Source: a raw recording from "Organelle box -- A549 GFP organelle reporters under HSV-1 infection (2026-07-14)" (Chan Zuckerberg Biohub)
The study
Live A549 human lung adenocarcinoma cells, each well carrying one GFP-tagged organelle marker, are left uninfected or infected with mCherry-tagged herpes simplex virus 1 (HSV-1) at MOI 3 and imaged on a spinning-disk confocal every 3 hours.

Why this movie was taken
It is one of 32 infected fields (wells C6, D6) with this marker; 17 uninfected fields (A6, B6) are the controls. The collection records organelle reporters alongside cell shape, nuclei and virus signal. Nobody chose this field for what it shows. Four panels of one field: top left, GFP-ATP1B3 (plasma membrane marker), a maximum projection that may not span the cells' whole depth; top right, label-free phase, one plane; bottom left, the virus's mCherry, which reports infected cells, one plane; bottom right, Hoechst (DNA), one plane. Six frames, at 0, 3, 6, 9, 12 and 15 h after virus was added; 0.351 µm per pixel. Contrast is fixed, with gamma 0.7, and the brightest parts can saturate. Bleaching, drift and focus are uncorrected. Cells can move, divide or detach unseen between frames.

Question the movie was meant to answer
Do the ATP1B3 reporter, cell shape, nuclei and virus signal change over 15 h after virus is added, and if so when and in which cells?

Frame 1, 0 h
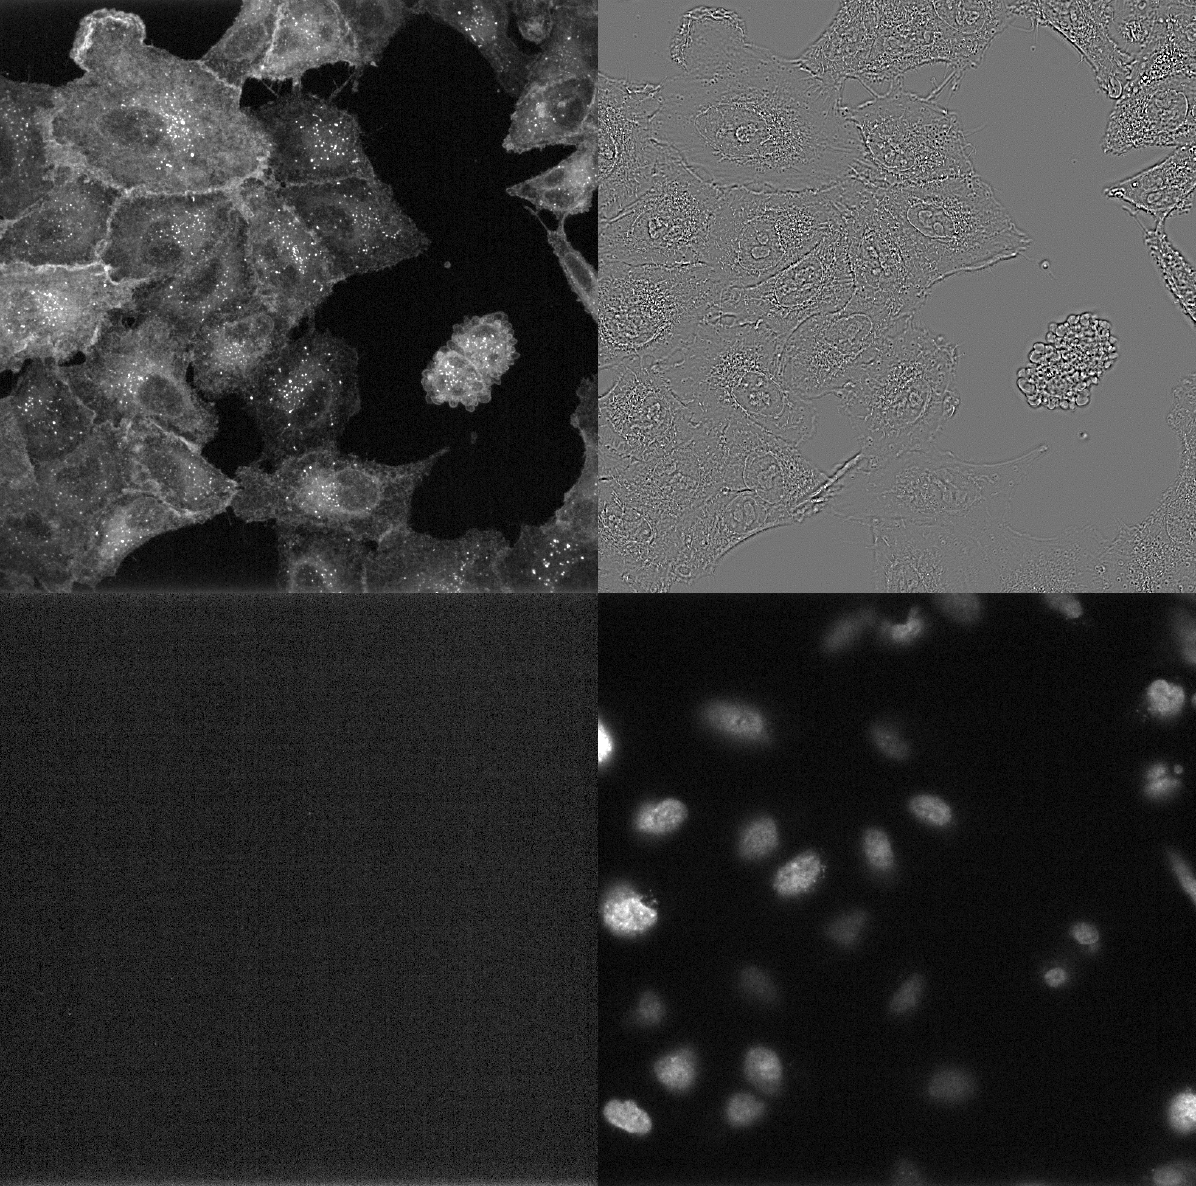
These A549 cells are an epithelial sheet with gaps, and GFP-ATP1B3 lets us follow their surface. ATP1B3 is a β subunit of the Na⁺/K⁺-ATPase: it helps the catalytic α subunit fold and leave the ER, and the assembled pump reaches the plasma membrane, where it maintains the sodium and potassium gradients. HSV-1 enters by membrane fusion, sends its DNA into the nucleus, and expresses genes in a cascade. In other work it then reorganises chromatin, shuts down host synthesis and loosens adhesion, so the experiment asks whether the reporter, cell shape and nuclei change as mCherry appears.

At 0 h the virus has just been added and no cell shows mCherry above background, as expected before viral genes are expressed. Most cells are flat and spread, with oval nuclei and clear nucleoli. ATP1B3 outlines cell contacts and ruffled free edges, and also fills bright puncta near many nuclei, probably endosomes or lysosomes. Expression varies from cell to cell, so each cell is best compared with itself.

One isolated, rounded pair is covered in blebs and holds two small, compact nuclei. It could be daughters finishing division or dying cells; either way, its state precedes any plausible effect of infection.

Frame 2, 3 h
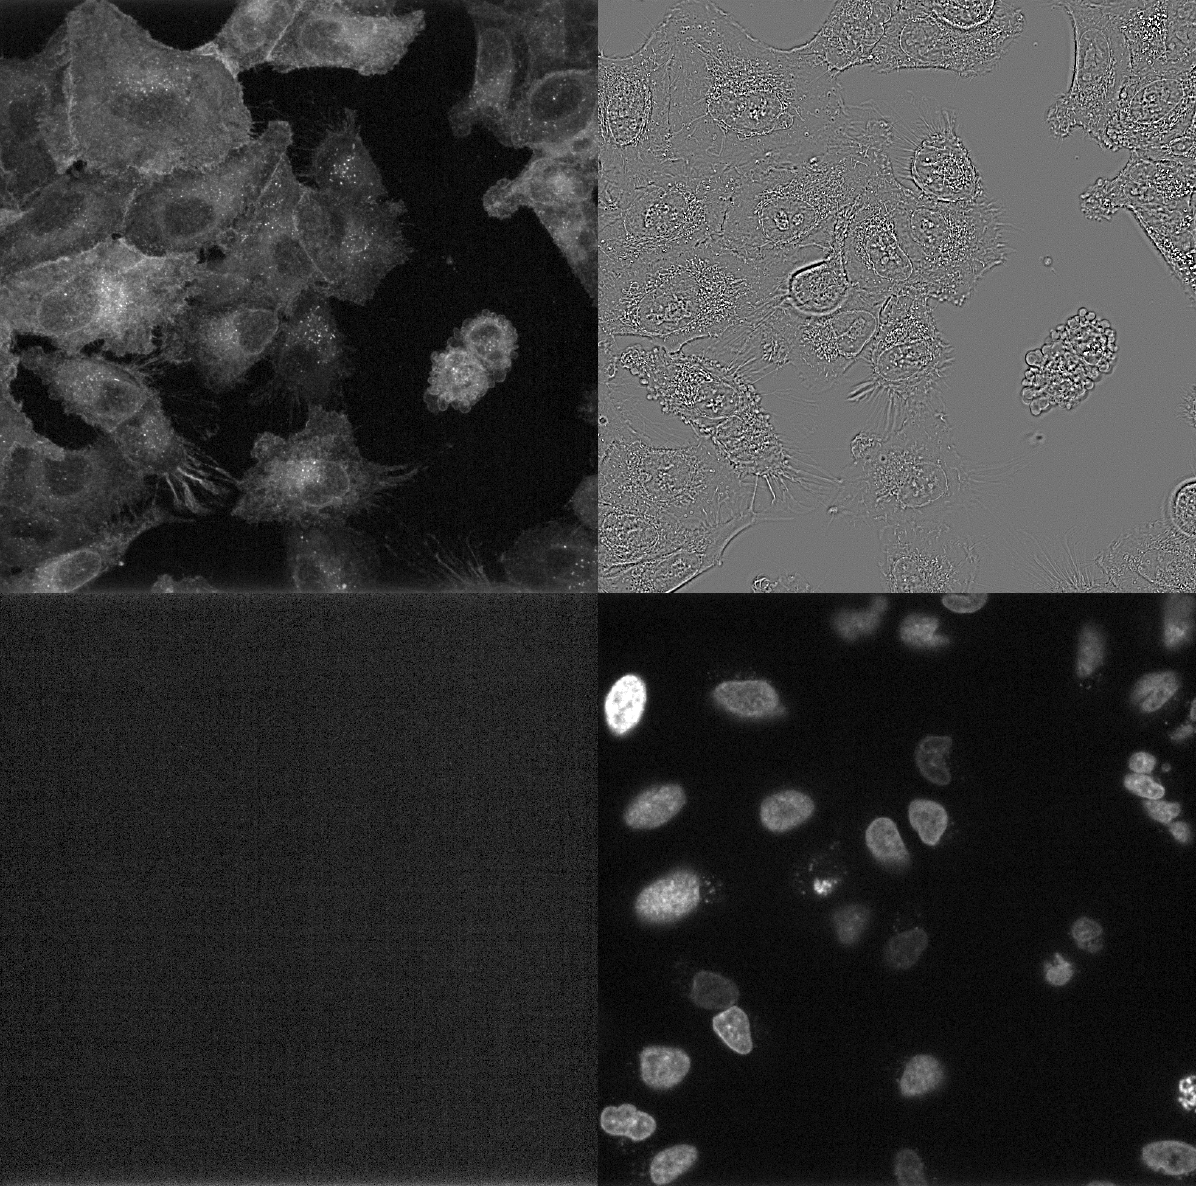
The cells are changing shape before any reporter-visible infection: mCherry is still at background in every cell, so viral entry and early expression could be under way without showing. Several cells have pulled in their margins, widening gaps in the lower sheet and leaving ATP1B3-lined retraction fibres attached to the substrate. This implies actomyosin contraction or weakened adhesion. Uninfected fields do the opposite over the same 3 h, with cells spreading into their gaps, so ordinary migration or imaging stress is a poor explanation and a response to the virus inoculum or early infection is likelier.

ATP1B3 is dimmer at many contacts and in the perinuclear puncta. Its level falls by about a fifth, no more than in one of three uninfected fields, so this is not yet evidence of altered trafficking. Nuclei look crisper and some more rimmed, but they were blurred at 0 h, so this is not yet evidence of viral chromatin marginalisation.

One rounded cell within the sheet and another at its edge contain clumped DNA, consistent with mitosis or death. The blebbing pair has not respread in 3 h, which argues against daughters that have just divided. Persistent blebbing shows a contractile cortex but not death, and neither nucleus has fragmented.

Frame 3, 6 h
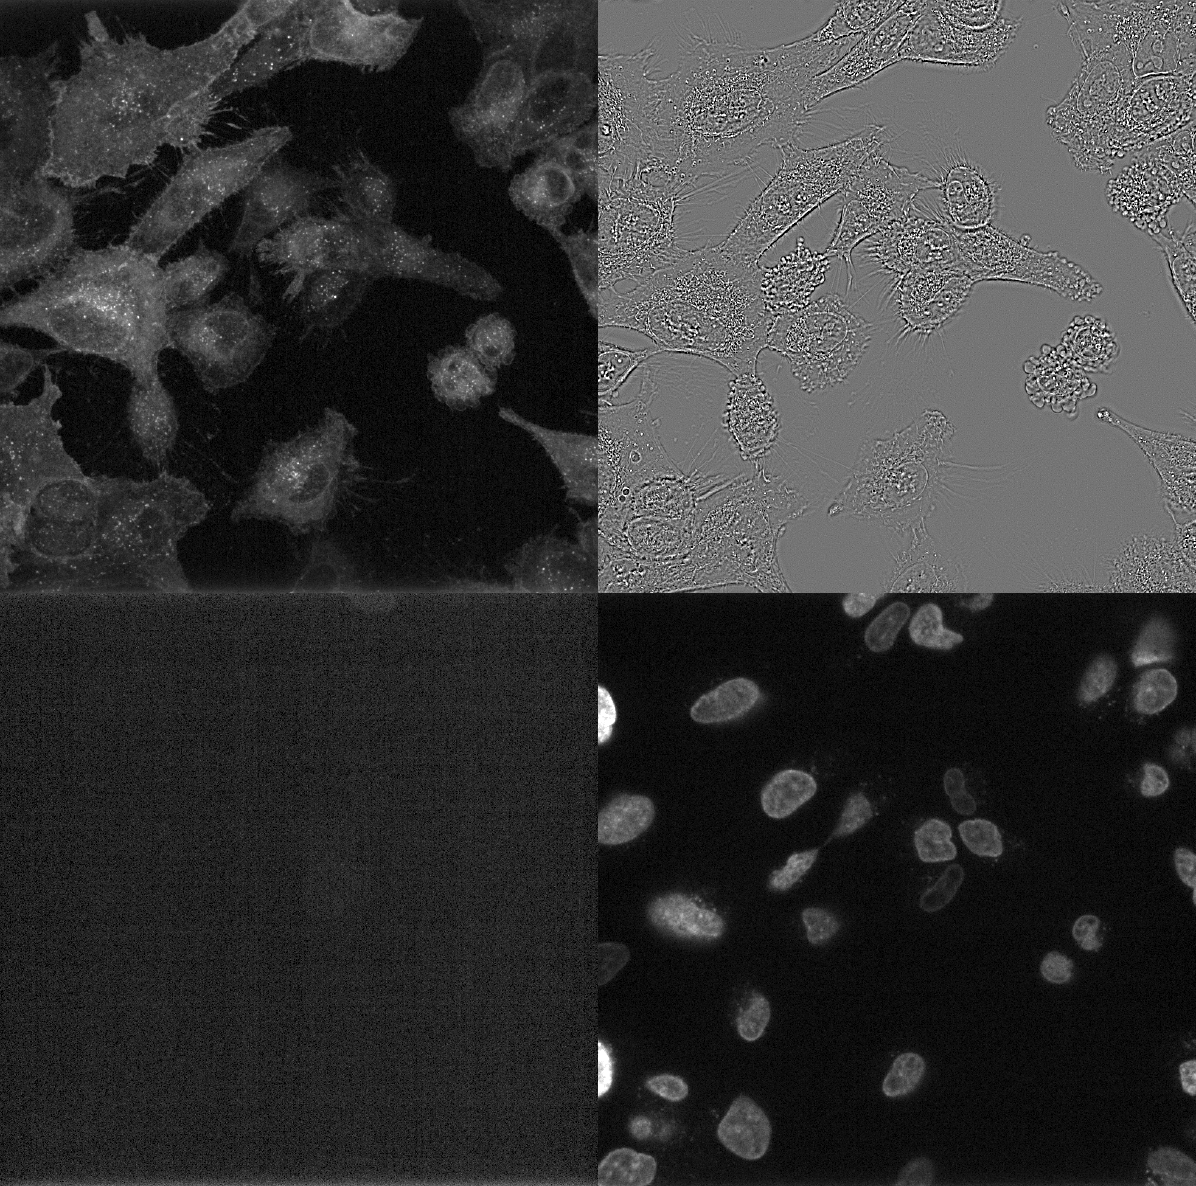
The epithelial sheet is coming apart into separate, contracted cells as the first virus signal appears. mCherry is clear in a rounded cell at the top edge and only just above background in one cell of the central cluster, so viral expression has begun there. Many mCherry-negative neighbours have also narrowed, pulling away and trailing retraction fibres. Uninfected fields have nearly or fully closed their gaps by this time, so the contraction belongs to the virus-treated wells: early infection below detection, or a response to the inoculum or to infected neighbours, could drive it.

ATP1B3 has lost its continuous contact lines where neighbours separated, while puncta persist. Cellular signal is down about 40% from the start, against 12–22% without virus, so bleaching alone does not explain it; lost junctions and host shutoff, which begins soon after HSV-1 entry in other work [PMC7925104], are candidates.

More nuclei show a DNA rim, including mCherry-negative ones, but sharper focus could contribute. The best case is the central cell just becoming positive: its nucleus is already a thin, hollow outline beside sharply focused neighbours that still hold textured chromatin, as expected if replication compartments are expanding.

Where the rounded cell held clumped DNA, two tapered nuclei are now joined by a thin DNA thread. This favours mitosis with incompletely separated chromosomes, though the division went unseen. One nucleus lies in a blebbing cell. The isolated blebbing pair remains unspread.

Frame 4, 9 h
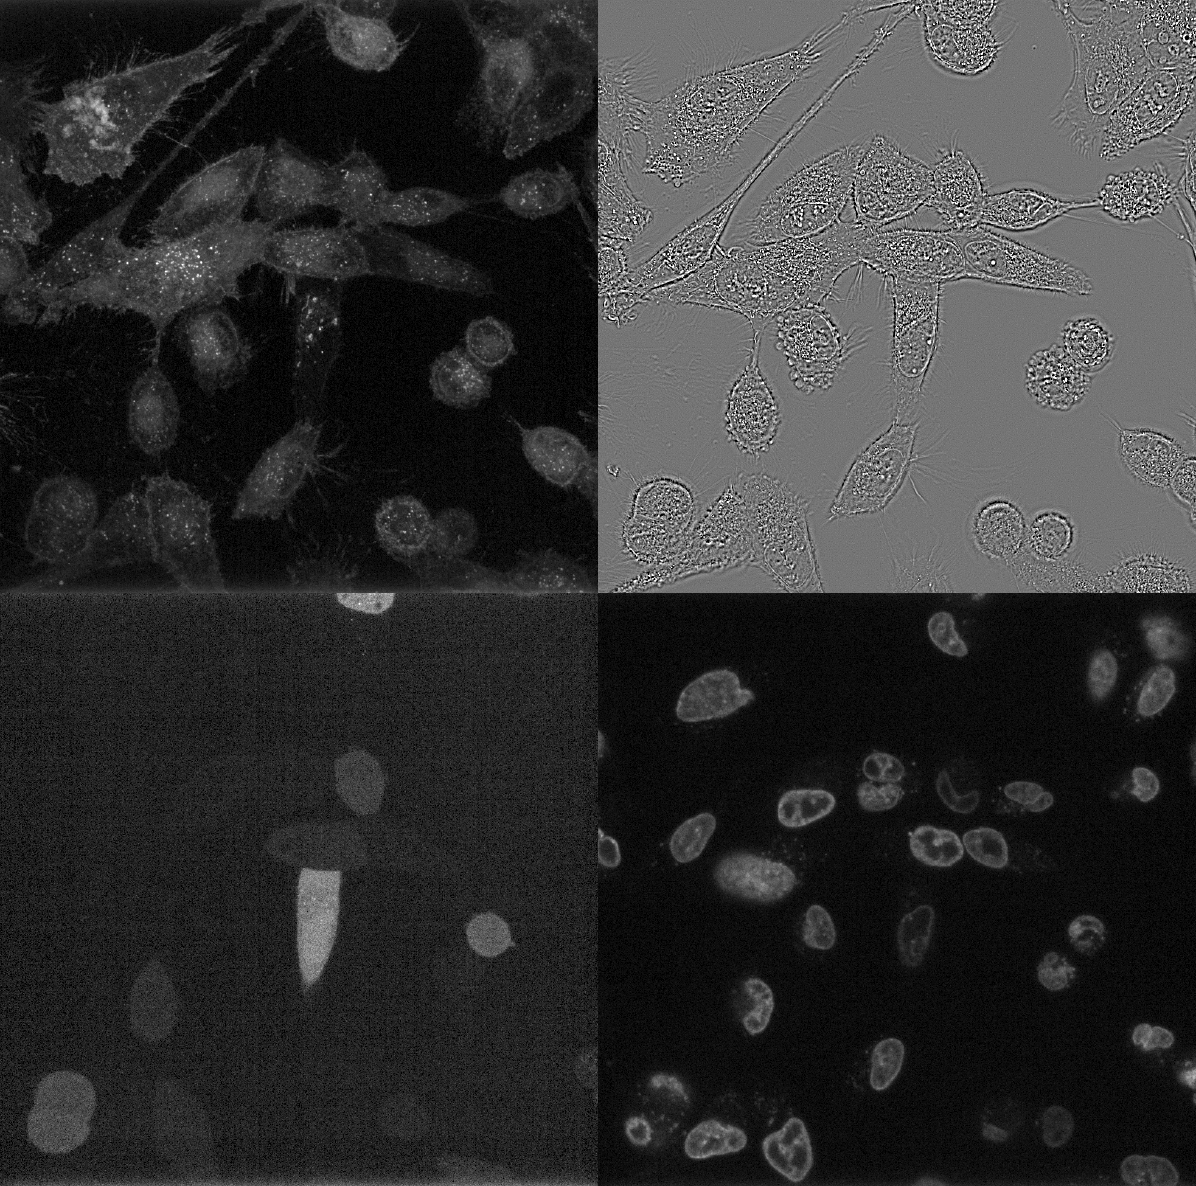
Viral gene expression now spreads through the field, unevenly as expected if cells differ in infecting dose or start time. The central cell that barely glowed at 6 h is probably the elongated one now bright with mCherry; several others are dimmer, and a few sit barely above background. The upper member of the blebbing pair is positive and has smoothed its surface, so it is alive and making protein; its partner still blebs and is at the limit of detection.

Chromatin is being pushed to the nuclear edge, leaving hollow centres and clumps. Focus is similar to 6 h, so this is probably real and fits expanding viral replication compartments. Some nuclei show it while mCherry is absent or barely detectable, suggesting that the reporter lags infection. One positive cell's DNA forms a crescent, but this is the outline of a hollow nucleus already indented at 3 h, probably bent around the cell centre as the cell rounded.

The thread-joined nuclei are no longer seen. A nearby cell now holds two small, round nuclei side by side, probably the same daughters in one cell after failed cytokinesis.

The brightest elongated cell holds ATP1B3 in coarse puncta with little at its margin. It was probably already dim and rich in puncta at 0 h, so infection need not have caused this, and the positive cell at the top edge keeps diffuse signal. One mCherry-negative cell gains a bright patch over its nucleus, either internal membrane or a surface fold. Contraction and rounding continue in positive and negative cells.

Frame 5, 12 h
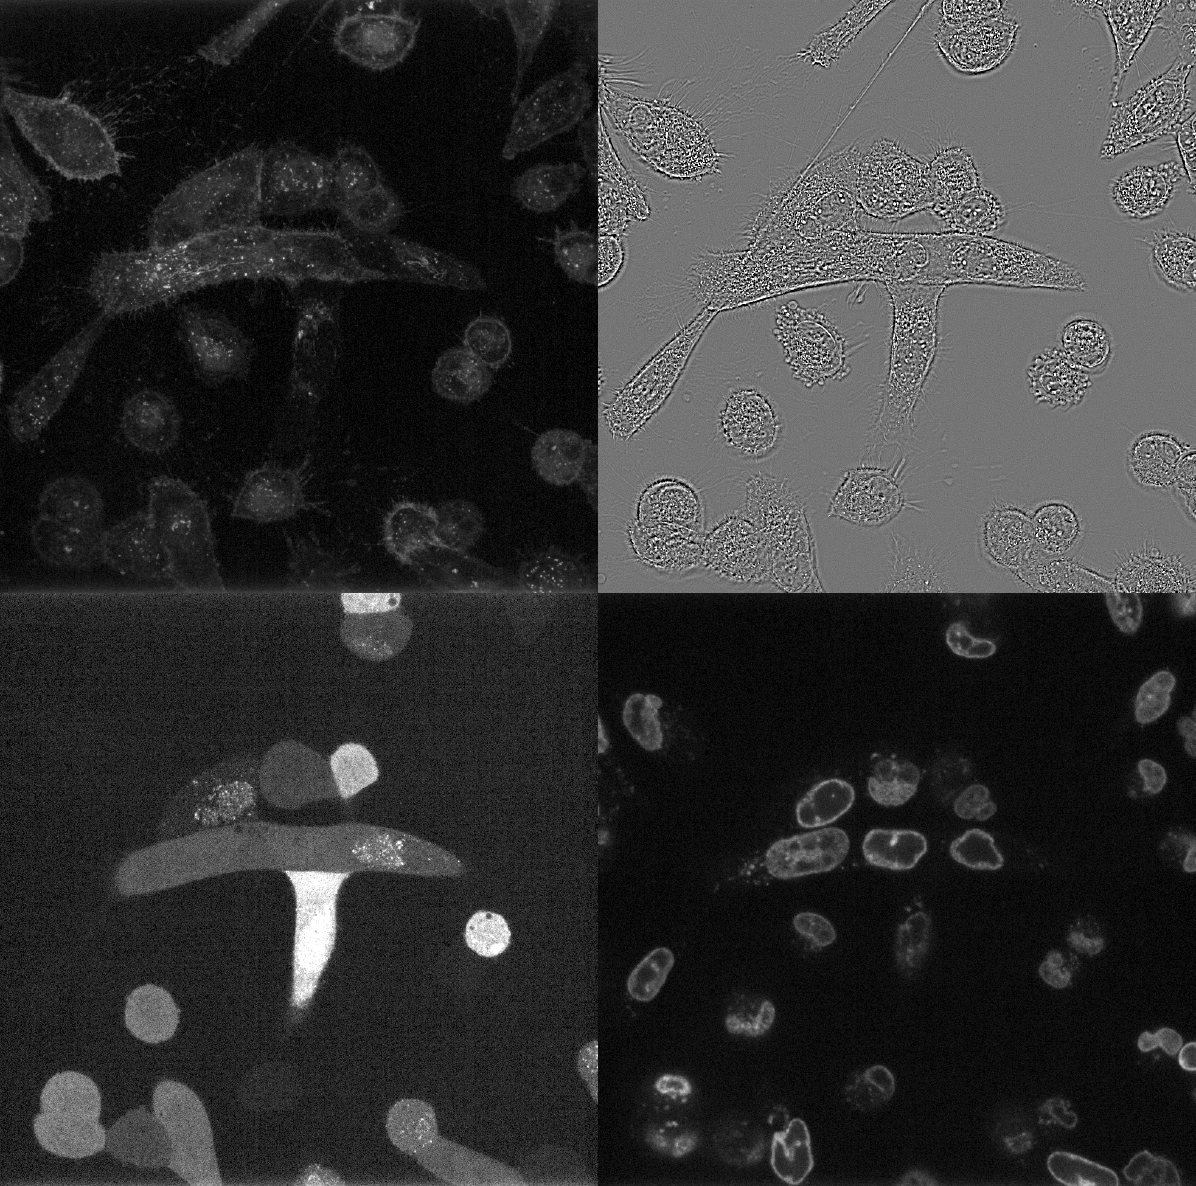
Some infected cells now appear to be fusing. At 9 h the central band held separate cells: one weakly mCherry-positive, one fainter, and the largest negative. Diffuse signal now runs almost evenly along it past at least three nuclei, within about a fifth, with no step where borders had been. Shared cytoplasm is the best explanation, probably through viral glycoproteins at the surface, although the ATP1B3 is still uneven along the band. The much brighter elongated cell abutting it keeps a sharp boundary, so contact alone does not mix contents.

mCherry also gathers in puncta over the hollow, rimmed nuclei at the band's tapered end and in its upper neighbour, and in several cells near the field's edges. Capsid or viral-protein assembly sites are possible, as are aggregates of a tagged viral protein, but the tag's identity is unknown.

The brightest cells have faint or broken Hoechst signal. The elongated cell's nucleus was already faint and hollow at 6 h, before its mCherry was bright, so faintness alone does not show damage; its outline is only now breaking into patches. In the bright rounded cells the nucleus may simply lie outside the imaged plane.

Several cells have retracted and rounded further, including some still mCherry-negative. The large ATP1B3 patch is gone from its contracted cell, so it was transient.

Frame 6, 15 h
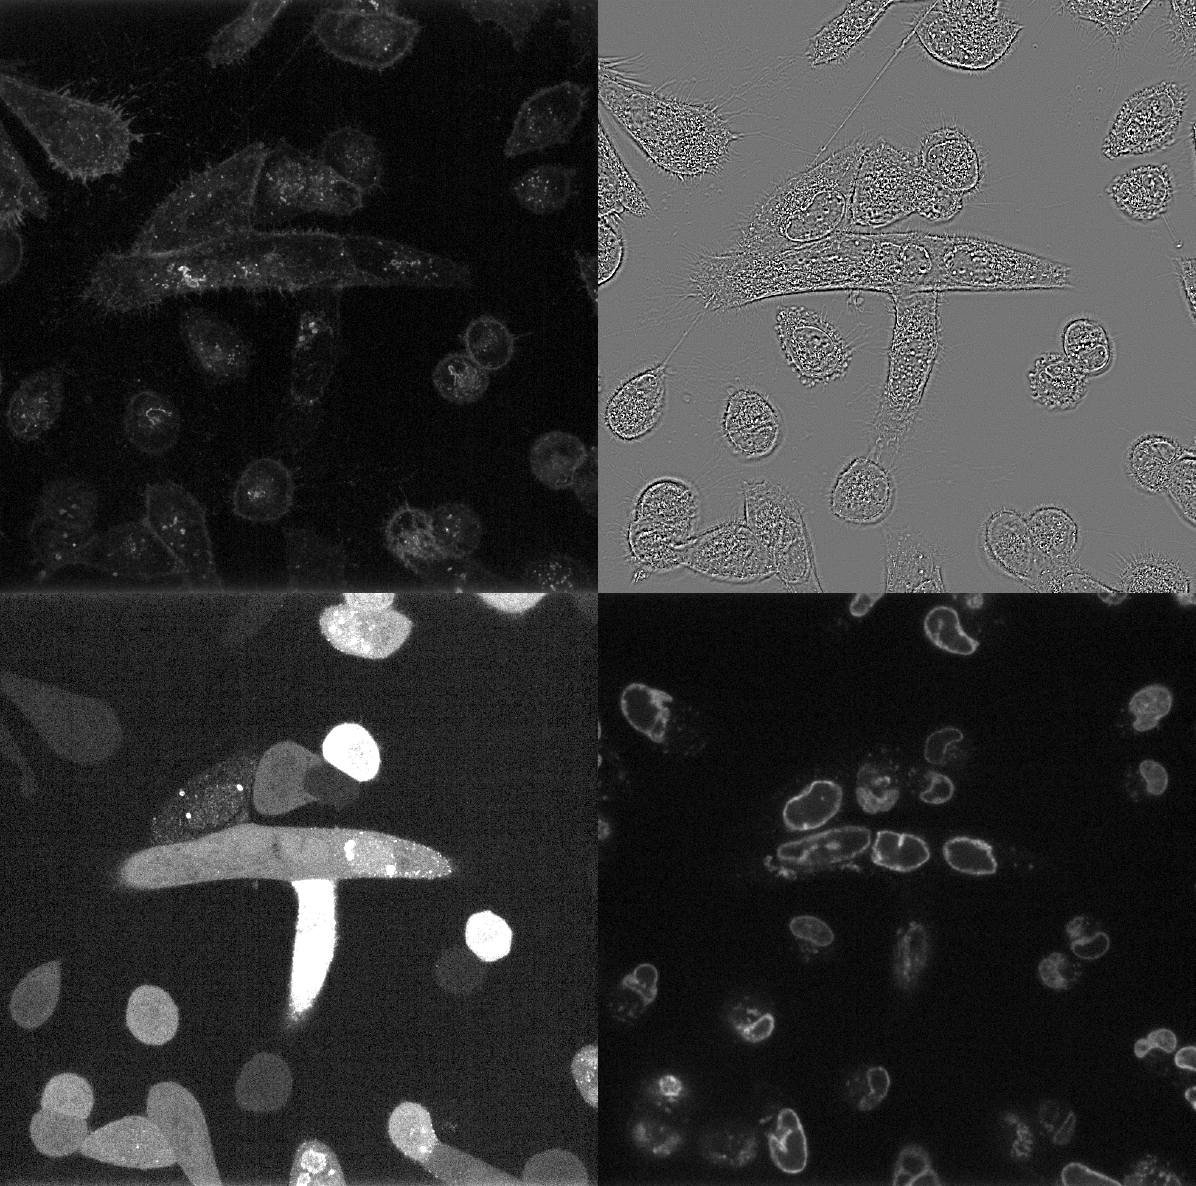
Infection is advancing on two fronts: viral protein builds up in cells already expressing, while late starters switch on. The spread cell with retraction fibres and its thin neighbour turn faintly mCherry-positive, and the first cell's chromatin has opened into a hollow rim. The cell that trailed from the fused band has become positive, contracted to a thin tether and deformed its nucleus. Some cells remain negative. The blebbing pair's second member, barely above background at 12 h, has more than doubled its signal, so both make viral protein.

The band still shares one nearly even diffuse signal, now about twice as strong above background, supporting fusion. Its largest nucleus, still textured at 12 h, has become hollow and rimmed like the other two. At its tapered end and in its upper neighbour, scattered mCherry puncta have largely given way to a few large foci at the nuclear edge plus smaller peripheral spots, perhaps merging assembly sites, aggregates or redistributed viral protein.

ATP1B3 gathers in coarse clusters and curved strands inside several infected cells, suggesting trapped or internalised membrane, though surface folds could contribute and some uninfected cells also hold bright perinuclear clusters. Cellular ATP1B3 is down about 70% from the start, against 16–28% in uninfected fields, so the decline is mostly not bleaching.

The brightest cell of the upper cluster again shows its nucleus, a hollow and deeply indented outline, so its absence at 12 h was probably focal plane rather than loss of DNA.

